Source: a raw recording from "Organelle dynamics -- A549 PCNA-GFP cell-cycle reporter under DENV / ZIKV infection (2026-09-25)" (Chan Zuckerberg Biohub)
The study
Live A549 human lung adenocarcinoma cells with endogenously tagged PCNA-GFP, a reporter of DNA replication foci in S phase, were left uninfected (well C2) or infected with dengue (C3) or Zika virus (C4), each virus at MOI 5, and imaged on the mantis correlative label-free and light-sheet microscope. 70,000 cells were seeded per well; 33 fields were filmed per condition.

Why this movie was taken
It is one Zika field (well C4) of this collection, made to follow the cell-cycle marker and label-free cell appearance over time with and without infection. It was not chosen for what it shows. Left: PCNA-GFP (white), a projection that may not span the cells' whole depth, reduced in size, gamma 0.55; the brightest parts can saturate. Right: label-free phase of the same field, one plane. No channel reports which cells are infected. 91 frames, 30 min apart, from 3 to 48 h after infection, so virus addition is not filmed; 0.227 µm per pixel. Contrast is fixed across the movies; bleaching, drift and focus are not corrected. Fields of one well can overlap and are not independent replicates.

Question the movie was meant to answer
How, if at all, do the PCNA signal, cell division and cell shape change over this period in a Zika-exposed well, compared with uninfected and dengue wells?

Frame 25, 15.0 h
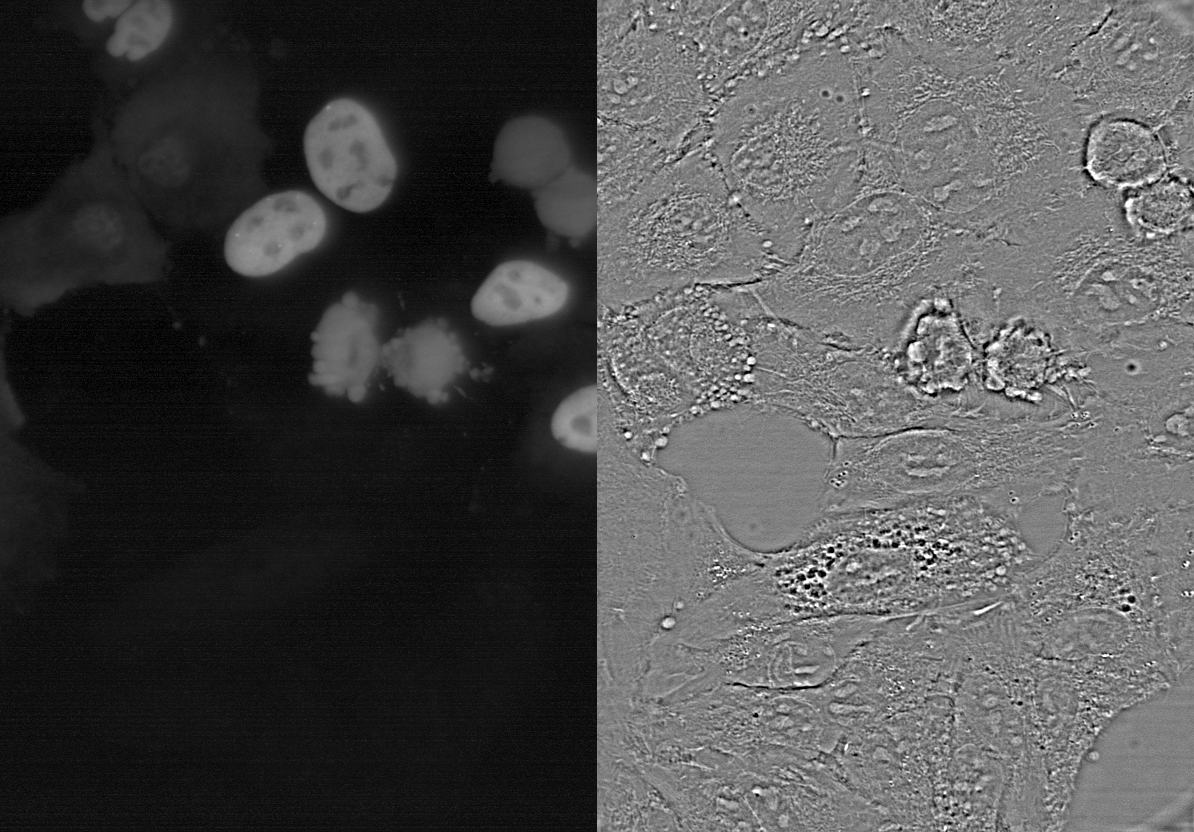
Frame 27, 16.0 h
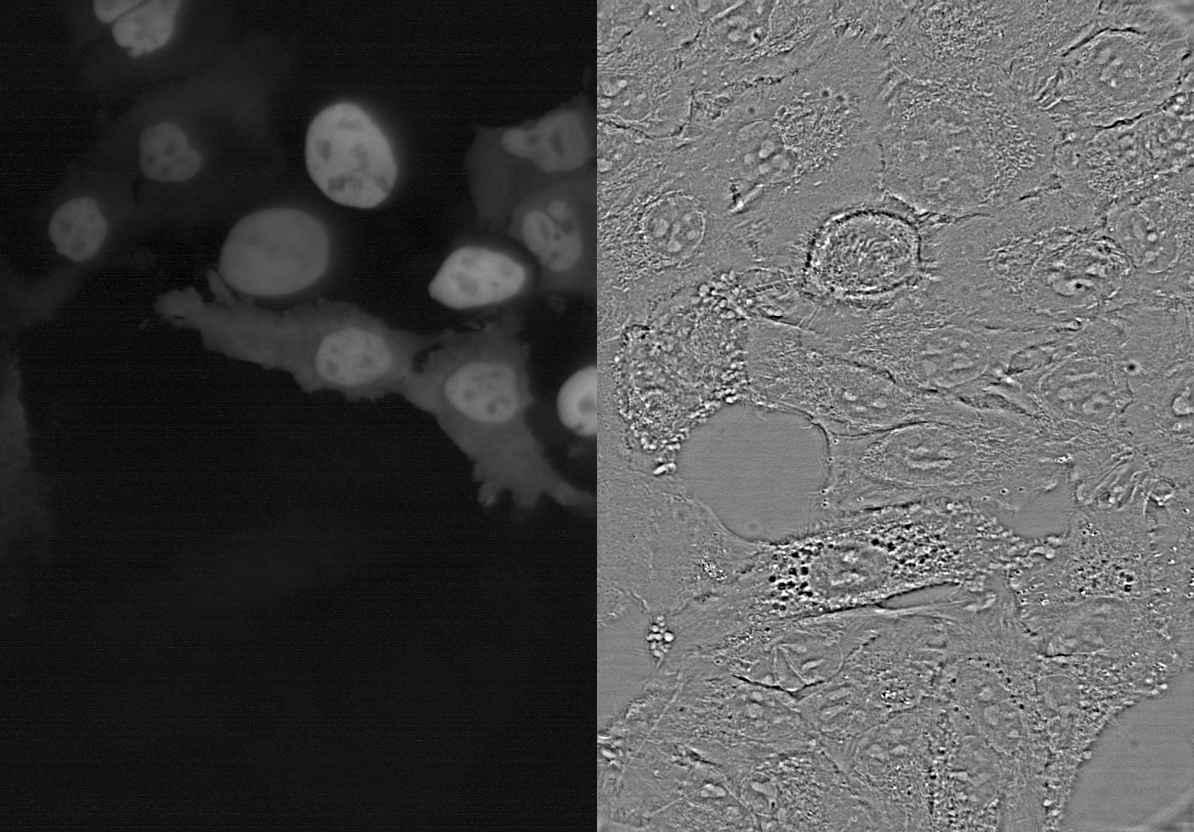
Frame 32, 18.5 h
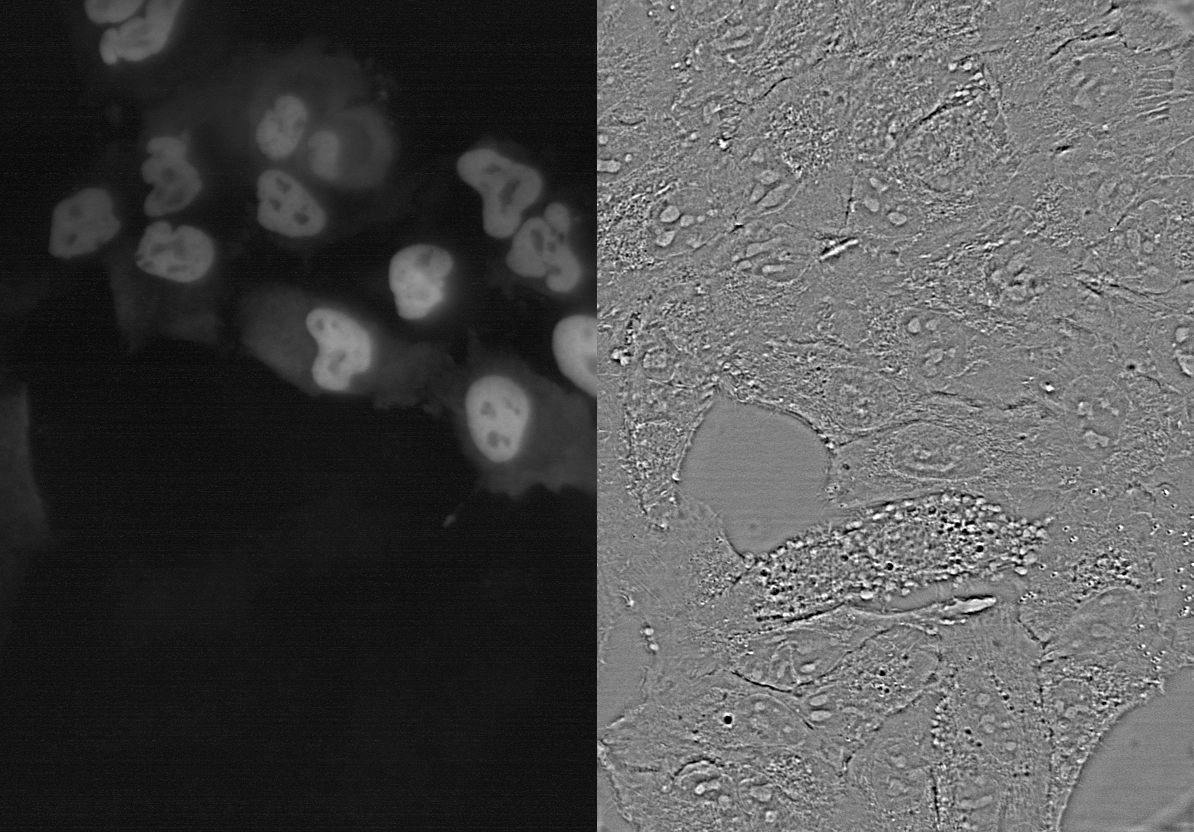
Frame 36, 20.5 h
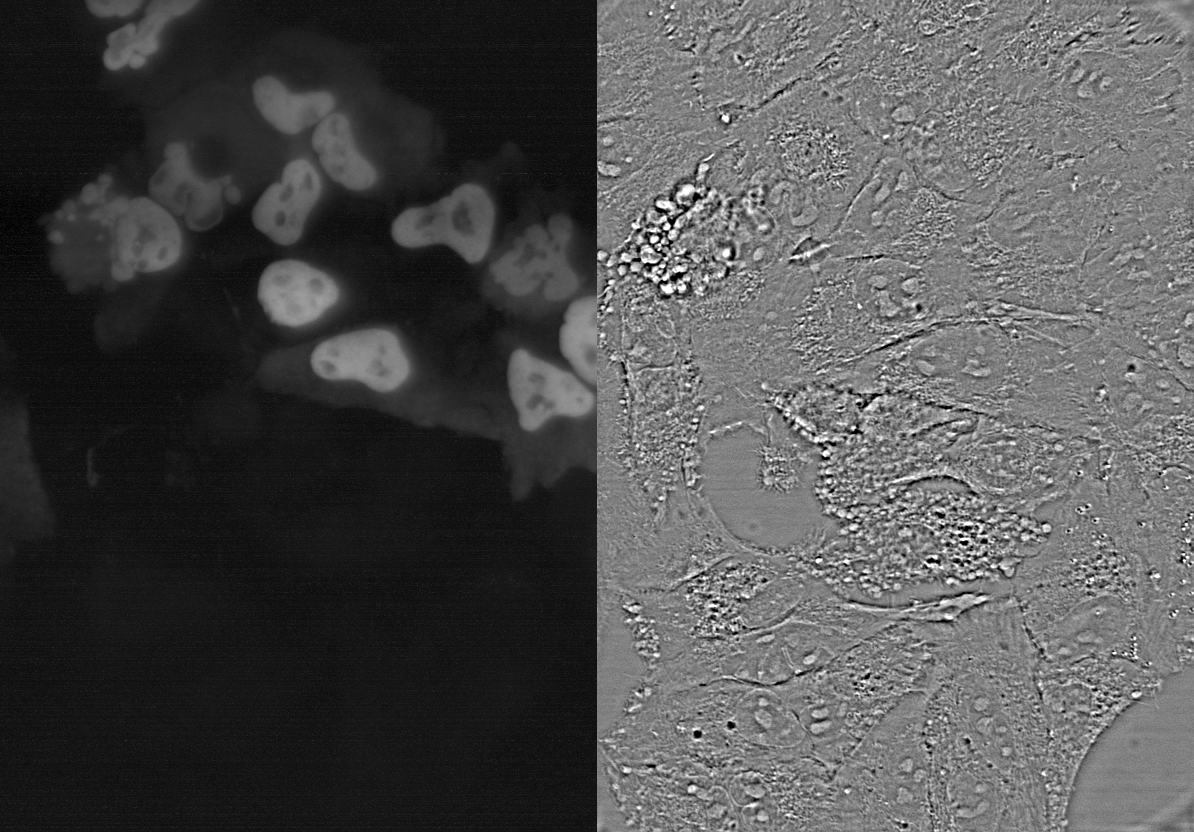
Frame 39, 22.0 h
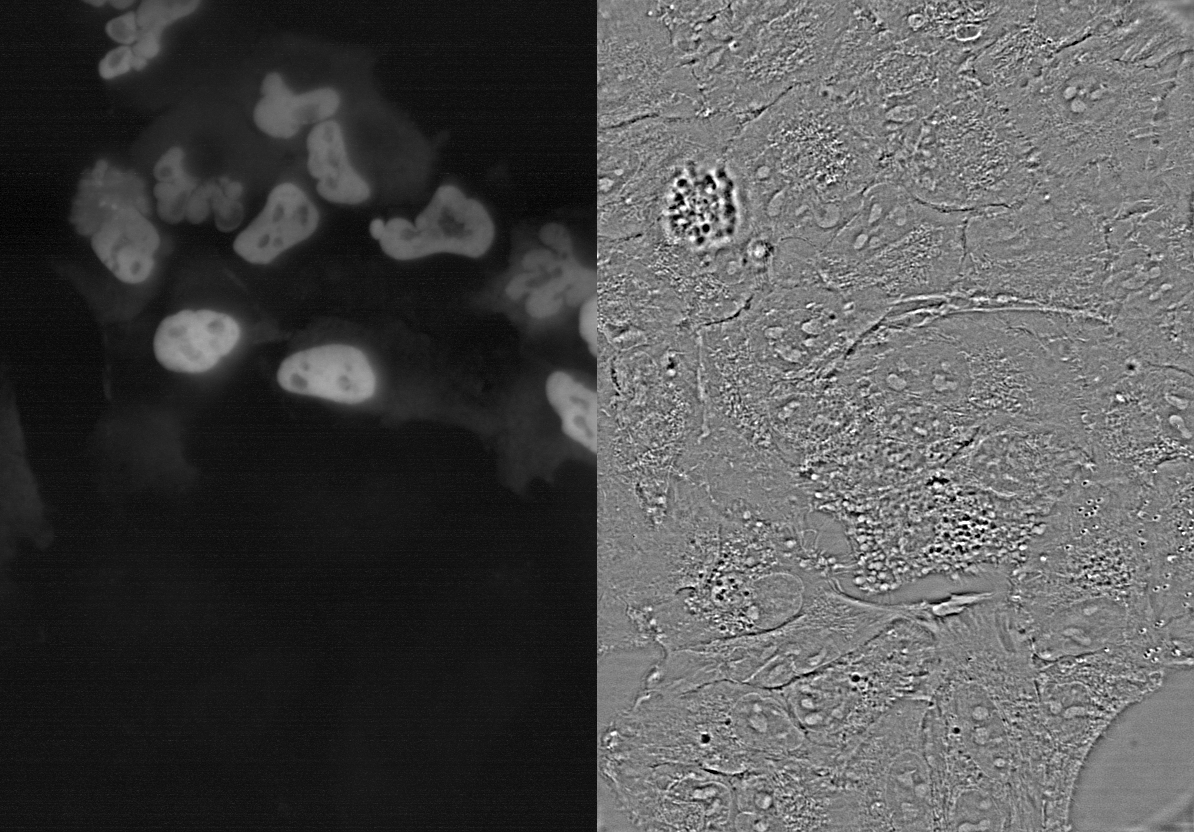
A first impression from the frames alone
Nuclear lobing arises after the envelope has closed, reverses in some cells, and also affects a nucleus that did not divide in the mitotic wave. Seen: the 15.0 h daughters first rebuild oval nuclei (16.0-17.0 h). One becomes bean-shaped at 18.0 h, strongly notched at 19.5 h and oval again by 20.5 h. The upper-left daughters are compact and round at 16.0 h and lobed by 17.0-19.5 h. The bright nucleus beside the dividing pair is oval and interphase throughout the wave, yet turns lumpy at 17.0-18.5 h and smooths again by about 20 h. Inference: for these nuclei the deformation is acquired in interphase, which weakens the notes' idea of lobes left over from mitosis. A shared mechanical cause would fit the timing: perinuclear ER or cytoskeletal remodelling, a weakened lamina, or crowding as several cells respread at once. The bright nucleus was also moving past the new daughters, so squeezing alone could explain its case. Lobed daughters also occur in an uninfected field, so the useful readout is timing and reversibility rather than lobing itself.

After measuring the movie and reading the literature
Newborn cell nuclei dent, with or without virus
In this Zika-exposed field 4 of 10 followed daughter nuclei look smooth soon after division and are notched hours later, and one of them smooths again, but 4 of 16 followed daughters in uninfected wells also become notched and two of those smooth again, so these movies give no sign that the virus is needed.

After division a cell rebuilds its nuclear envelope, respreads and regains a flat nucleus. The first reader proposed that nuclei in this Zika-exposed field became lobed only after that, and that some recovered. The deciding tests, 3D imaging and comparison at equal crowding with an infection marker, cannot be run on these files. What follows concerns projected outlines.

The description holds in part. Of ten daughters followed, four look smooth first and notched later. Only one measurably recovers: the left daughter of the 15.0 h division goes from solidity 0.98 to 0.90 at 20.0 h and back to 0.98 at 21.0 h, then dents again by 23.5 h. The upper-left pair becomes lobed without recovering before tracking fails. The right pair is irregular at its first clear frames, against the general claim.

The bright undivided nucleus is not lobed in outline (0.97 or more). It shows surface folds and a dim sector, while its projected area and total signal fall and recover. About half of that signal loss comes before the folds, so movement out of the imaged depth probably contributes. It entered from the right edge at 12.5 h, so its own recent history is unknown. The passing bright nucleus does not clearly dent its neighbour: the notch faces away and starts at a gap of 15-20 µm, although the gap is smallest when the notch is deepest.

Uninfected wells show the same change. Four of 16 followed daughters, in two of three movies, become notched after a smooth stage. Two, both in one movie, recover: 0.98 to 0.92 to 0.98, and 0.96 to 0.91 to 0.98. A third reaches 0.85 and stays cleft. The remaining twelve stay nearly smooth, start lobed or could not be measured. One of two daughters in another Zika field notches and recovers; neither of two dengue daughters does.

Thus infection is not needed for notching in the nuclei counted, and the simplest reading is ordinary mechanics of soft early-interphase nuclei (about 0.75). The mechanism is untested. A projection could hide folds already present while a new daughter is tall, which would remove the 'acquired later' part (about 0.2). That matters because the nearest known account, the nuclear drop model (PMC12910434), places wrinkles at reassembly and smoothing during spreading. Only the order of events in A549 cells would be new. Zika gathers cytoskeleton round the nucleus (PMC10766649) and could deepen or prolong lobing: the deepest, longest-lasting examples I saw are in this field. That difference was judged by eye, with unequal crowding, and is not evidence of a viral effect.

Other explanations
1. Zika-driven perinuclear remodelling or lamina weakening: about 0.15 as main cause. For: Zika gathers cytoskeleton round the nucleus (PMC10766649); deepest persistent lobing seen here. Against: notching in 4 of 16 uninfected daughters at similar times. A contribution to depth or persistence is not excluded.
2. Lobes already present at reassembly, hidden in projection while the new daughter is still tall: about 0.2 for A, B and the upper-left pair; about 0.4 for the right pair. The known drop model puts wrinkles at reassembly. Only 3D data can decide.
3. X squeezing A: about 0.15. For: the gap is smallest (3.6 µm) at the deepest notch (f34-35). Against: the notch faces 112-147 degrees away from X at f30-36, begins with a gap of 15-20 µm, and A dents again with X 22-26 µm away.
4. A respreading neighbour squeezing X: about 0.4 as contributor. X's first dimple (f28-29) is on the side facing the right-hand daughter (direction judged by eye).
5. Depth, tilt or focus: about 0.5 as contributor to X; about 0.1 for A, whose area stays at 187-222 µm2 with a clean edge.
6. Early death: unlikely for A and X, which recover; possible for UL2, next to a blebbing, rounding cell at 20.5 h.

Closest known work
Nearest: PMC12910434 (opened at passages), the nuclear drop model. Its introduction says, citing earlier work in fibroblasts, cancer and stem cells, that wrinkles develop after mitosis during nuclear assembly and smooth as the cell spreads and flattens the nucleus. Same: interphase wrinkling and smoothing without infection. Differs: endothelial cells under shear; here some A549 nuclei look smooth in projection first and notch hours later. What is left as new is only that order of events in projected A549 nuclei, which may not survive 3D imaging.
PMC6726894 (opened at passages): nuclei flatten from early G1 towards S phase in HeLa and other cells; height, not notches.
PMC10766649 (opened at passages): Zika gathers cytoskeleton round the nucleus through SUN2 and NS1 at 24 h; no nuclear notching measured in the passages read.
PMC4350100 (opened at passages): nuclear lobulation after YB-1 loss, from faulty envelope reassembly.
PMC7072206 (opened at passages): doughnut nuclei from persistent microtubules and Golgi at mitotic exit.
PMC10338514 (abstract only): inward nuclear shape fluctuations in late G2 and prophase.
PMC8534263 (abstract only): lobulated nuclei after ZO-2 loss, involving microtubules.

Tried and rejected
Adaptive thresholding picked up cytoplasm in new daughters; replaced by gradient-maximising tracks and a half-maximum contour for A and X. Tracks that merged touching nuclei, hooked into nucleoli or caught replication foci were discarded: UL1 after f36, the right pair after its first frames, T2, C2_0354 e1, e2 and later t1 and t2, C2_0080 a1 and a2 in a check, c1, and d1 and d2 at f79. Watershed rescued C2_0354 u1 and u2 to f79 and the C2_0080 a-pair to f33; C2_0092 failed after f37. These exclusions were made by eye and not blinded. 
My earlier use of the C2_0092 pair as acquired notching is withdrawn: it is lobed from its first clear frames. 
'X causes A's notch' was tested and not supported. No statistical comparison between wells was made: too few, non-independent nuclei.

